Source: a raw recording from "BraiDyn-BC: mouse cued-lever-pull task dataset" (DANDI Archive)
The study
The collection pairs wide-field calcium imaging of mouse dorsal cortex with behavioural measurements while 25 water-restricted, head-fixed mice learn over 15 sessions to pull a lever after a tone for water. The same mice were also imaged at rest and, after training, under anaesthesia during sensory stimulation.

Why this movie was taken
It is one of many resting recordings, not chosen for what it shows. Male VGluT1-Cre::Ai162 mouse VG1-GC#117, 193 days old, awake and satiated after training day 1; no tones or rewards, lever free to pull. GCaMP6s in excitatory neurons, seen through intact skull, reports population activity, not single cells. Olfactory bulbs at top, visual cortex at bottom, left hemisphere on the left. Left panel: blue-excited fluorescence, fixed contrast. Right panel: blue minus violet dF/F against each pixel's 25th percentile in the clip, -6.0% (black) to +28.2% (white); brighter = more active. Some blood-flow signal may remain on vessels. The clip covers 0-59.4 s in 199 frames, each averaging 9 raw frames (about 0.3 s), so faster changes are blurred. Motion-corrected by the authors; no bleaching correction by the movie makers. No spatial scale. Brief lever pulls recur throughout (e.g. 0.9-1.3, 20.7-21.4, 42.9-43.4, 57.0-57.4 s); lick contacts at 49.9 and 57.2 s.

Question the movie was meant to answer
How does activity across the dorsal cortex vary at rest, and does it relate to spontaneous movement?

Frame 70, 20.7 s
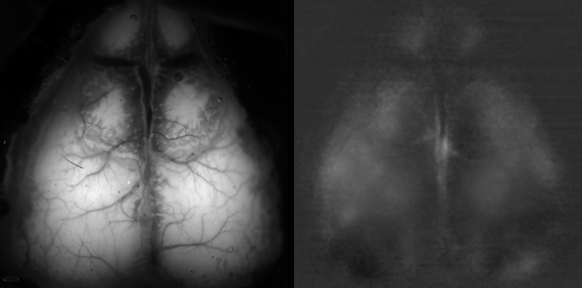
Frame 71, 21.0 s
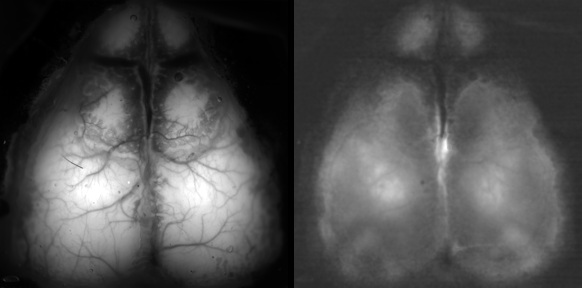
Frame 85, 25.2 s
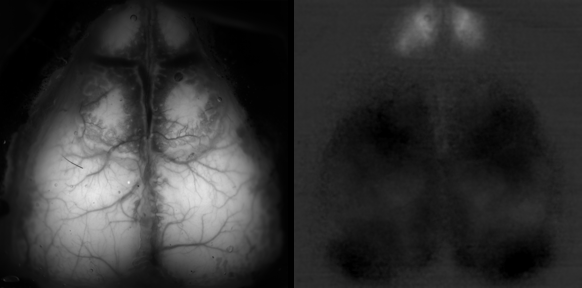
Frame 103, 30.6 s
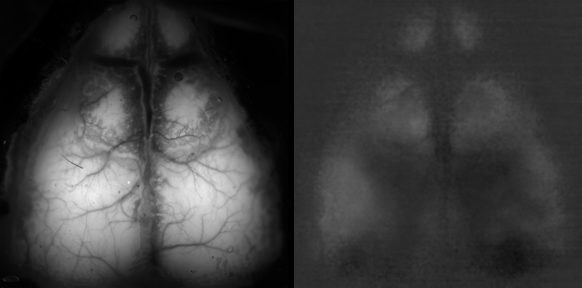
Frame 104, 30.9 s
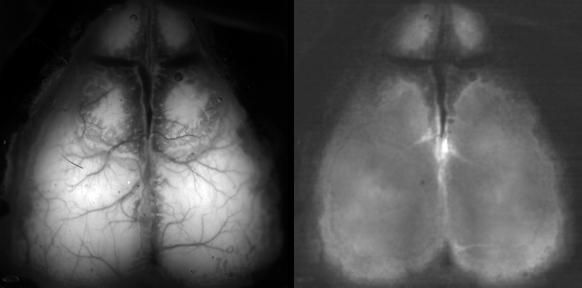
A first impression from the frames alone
Sinus brightens along two edges around a dark core at movement onset, as a narrowing vein might. Frames: at 20.7-21.0, 30.9, 43.5 and 57.6 s the sinus brightens with measured movement. In its anterior part the signal forms two parallel streaks around a dark core, and at 30.9 s the joining veins brighten too. A sideways brain shift should brighten one edge and darken the other, whereas both edges brighten. Known: most dural vessels constrict during locomotion in mice (PMC4181491). Inference: venous narrowing or emptying, perhaps from raised intracranial pressure as the trunk tenses, uncovers fluorescent tissue at both margins. Motion in depth remains possible. If real, these routine recordings contain a readout of venous mechanics.

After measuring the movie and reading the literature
Brain's midline vein brightens when mice move
In one mouse, the big vein along the top of the brain and the veins feeding it often light up as a bout of lever pulling starts, perhaps because they briefly hold less light-absorbing blood, as already reported in walking mice; much of the dark centre comes from the display, and narrowing was not seen.

As a bout of lever pulling starts, the superior sagittal sinus of this mouse, and the ends of veins joining it, often brighten abruptly. The midline excess exceeds 5 points at 6 of 8 bout starts here and at 18 of 31 across the mouse's three movies, more than shifted pull times give (p 0.0054, 0.0054, 0.027). The claim must stop there. Taking every pull, only 21 of 52 show it and timing is no longer better than chance (p 0.055-0.43); later pulls in a bout rarely do, and choosing bout starts was post hoc. Of three other mice, one shows vein stubs lighting up by eye, without a significant pull-timed test, and two do not show it.

The first reader's striking detail, two streaks around a dark core, is partly made by the display. The right panel suppresses dim pixels: its response per unit of blue change falls from about 1 to about 0.2, at the midline and elsewhere. In the undamped left panel the most anterior core brightens by 11-13% and the second edge vanishes; further back a weaker two-edged pattern is real. The brightening itself is in the left panel, so neither damping nor frame averaging made it.

Narrowing, the proposed cause, failed its direct test: the dark band keeps its width to well under 2% anteriorly and changes by 1.3% posteriorly. The best remaining reading is that the veins briefly hold less absorbing blood, by emptying or flattening in depth. For it: the signal is vein-shaped, an estimate of violet change rises 7-9% over the sinus but hardly over lateral cortex, and distant vessels do not change alike. Against it: blue rises about three times more than violet, and the raw violet channel that would settle this was not available. Shift, stretch and focus terms fit poorly beside a midline brightness term, but depth motion at the midline cannot be excluded from a flat image. Intracranial pressure and trunk tensing are untested.

The source passages read do not mention the sinus. The biology is largely in print: PMC11931294 reports an early haemoglobin fall in veins draining to the sinus at locomotion onset, with white borders along them, and suggests compression by intracranial pressure. PMC4181491 reports dural constriction; PMC12119086 suspects the sinus of contaminating midline fluorescence. What is added is modest: a sinus signal tied to bouts of small movement, seen through intact skull and surviving simple two-colour subtraction, mainly in one mouse. Midline 'activity' at movement onset deserves suspicion.

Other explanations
1. Motion in depth or non-rigid shift at the midline, about 18%. FOR: movement-linked; authors correct one rigid shift per frame; no width change. AGAINST: shift, stretch and focus terms barely raise R2 (0.32 to 0.38; -0.01 to 0.10; still negative in two events; the fits lack a constant term, so only the comparison counts), while a midline brightness band gives 0.49-0.80; in-plane shifts, at most about 0.25 px, do not track the sinus (r -0.09 to 0.23; focus term -0.29); remote vessels do not change alike. Depth motion local to the midline is not excluded.
2. Neural activity of medial cortex or scattered GCaMP light as main source, about 15%. FOR: blue far exceeds violet. AGAINST: violet estimate rises, vein-shaped branches, weak sinus response at the 13.8 s flash.
3. Display or processing alone, about 5%. It makes much of the anterior dark core, not the brightening, which is in the undamped left panel. Averaging 9 raw frames blurs onset order but cannot draw vein-shaped brightening; the 25th-percentile baseline sets the zero only. The clip was not chosen for this, but is one minute of ten.

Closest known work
PMC11931294 (opened): nearest. In awake head-fixed mice, haemoglobin in large veins draining to the sagittal sinus and in meningeal veins falls early at locomotion onset; a caption says white borders along these veins indicate constriction; compression by raised intracranial pressure is suggested. Same: vessels, timing, sign, edge pattern. Differs: treadmill walking, thinned skull over barrel cortex, haemoglobin spectroscopy. Left as new: the sinus itself, lever-pull bouts, intact skull, and survival through two-colour GCaMP subtraction, mainly in one mouse.
PMC4181491 (opened): most dural vessels constrict in locomotion (29 vessels, -11.2%), 8 unresponsive, 3 dilate; two-photon over somatosensory cortex, not the sinus. The first reader cited it correctly.
PMC12119086 (opened in part): GFP signal rises about 1% at locomotion onset from vessel changes; suspects the sagittal sinus contributes in midline cortex; does not map it.
PMC9010417 (not opened): locomotion alters sensory-evoked haemodynamics.

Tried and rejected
Lateral narrowing: raw trough width with simulated narrowing as positive control; not found. 'Every pull brightens the sinus': rejected, all-pull shift tests p 0.055-0.43; narrowed to bout starts. Shift, stretch and focus model: explains little. First ROIs for other movies were misplaced, by 10 px in rec_16130720, giving a false negative, corrected by registration. Sinus-cortex lag: broad, weak peaks (0.30-0.44), not used. Blue spots in the violet estimate over lateral cortex coincide with the brightest left-panel areas and were read as clipping (inference). PMC10525101, opened from memory as a lead, was unrelated.

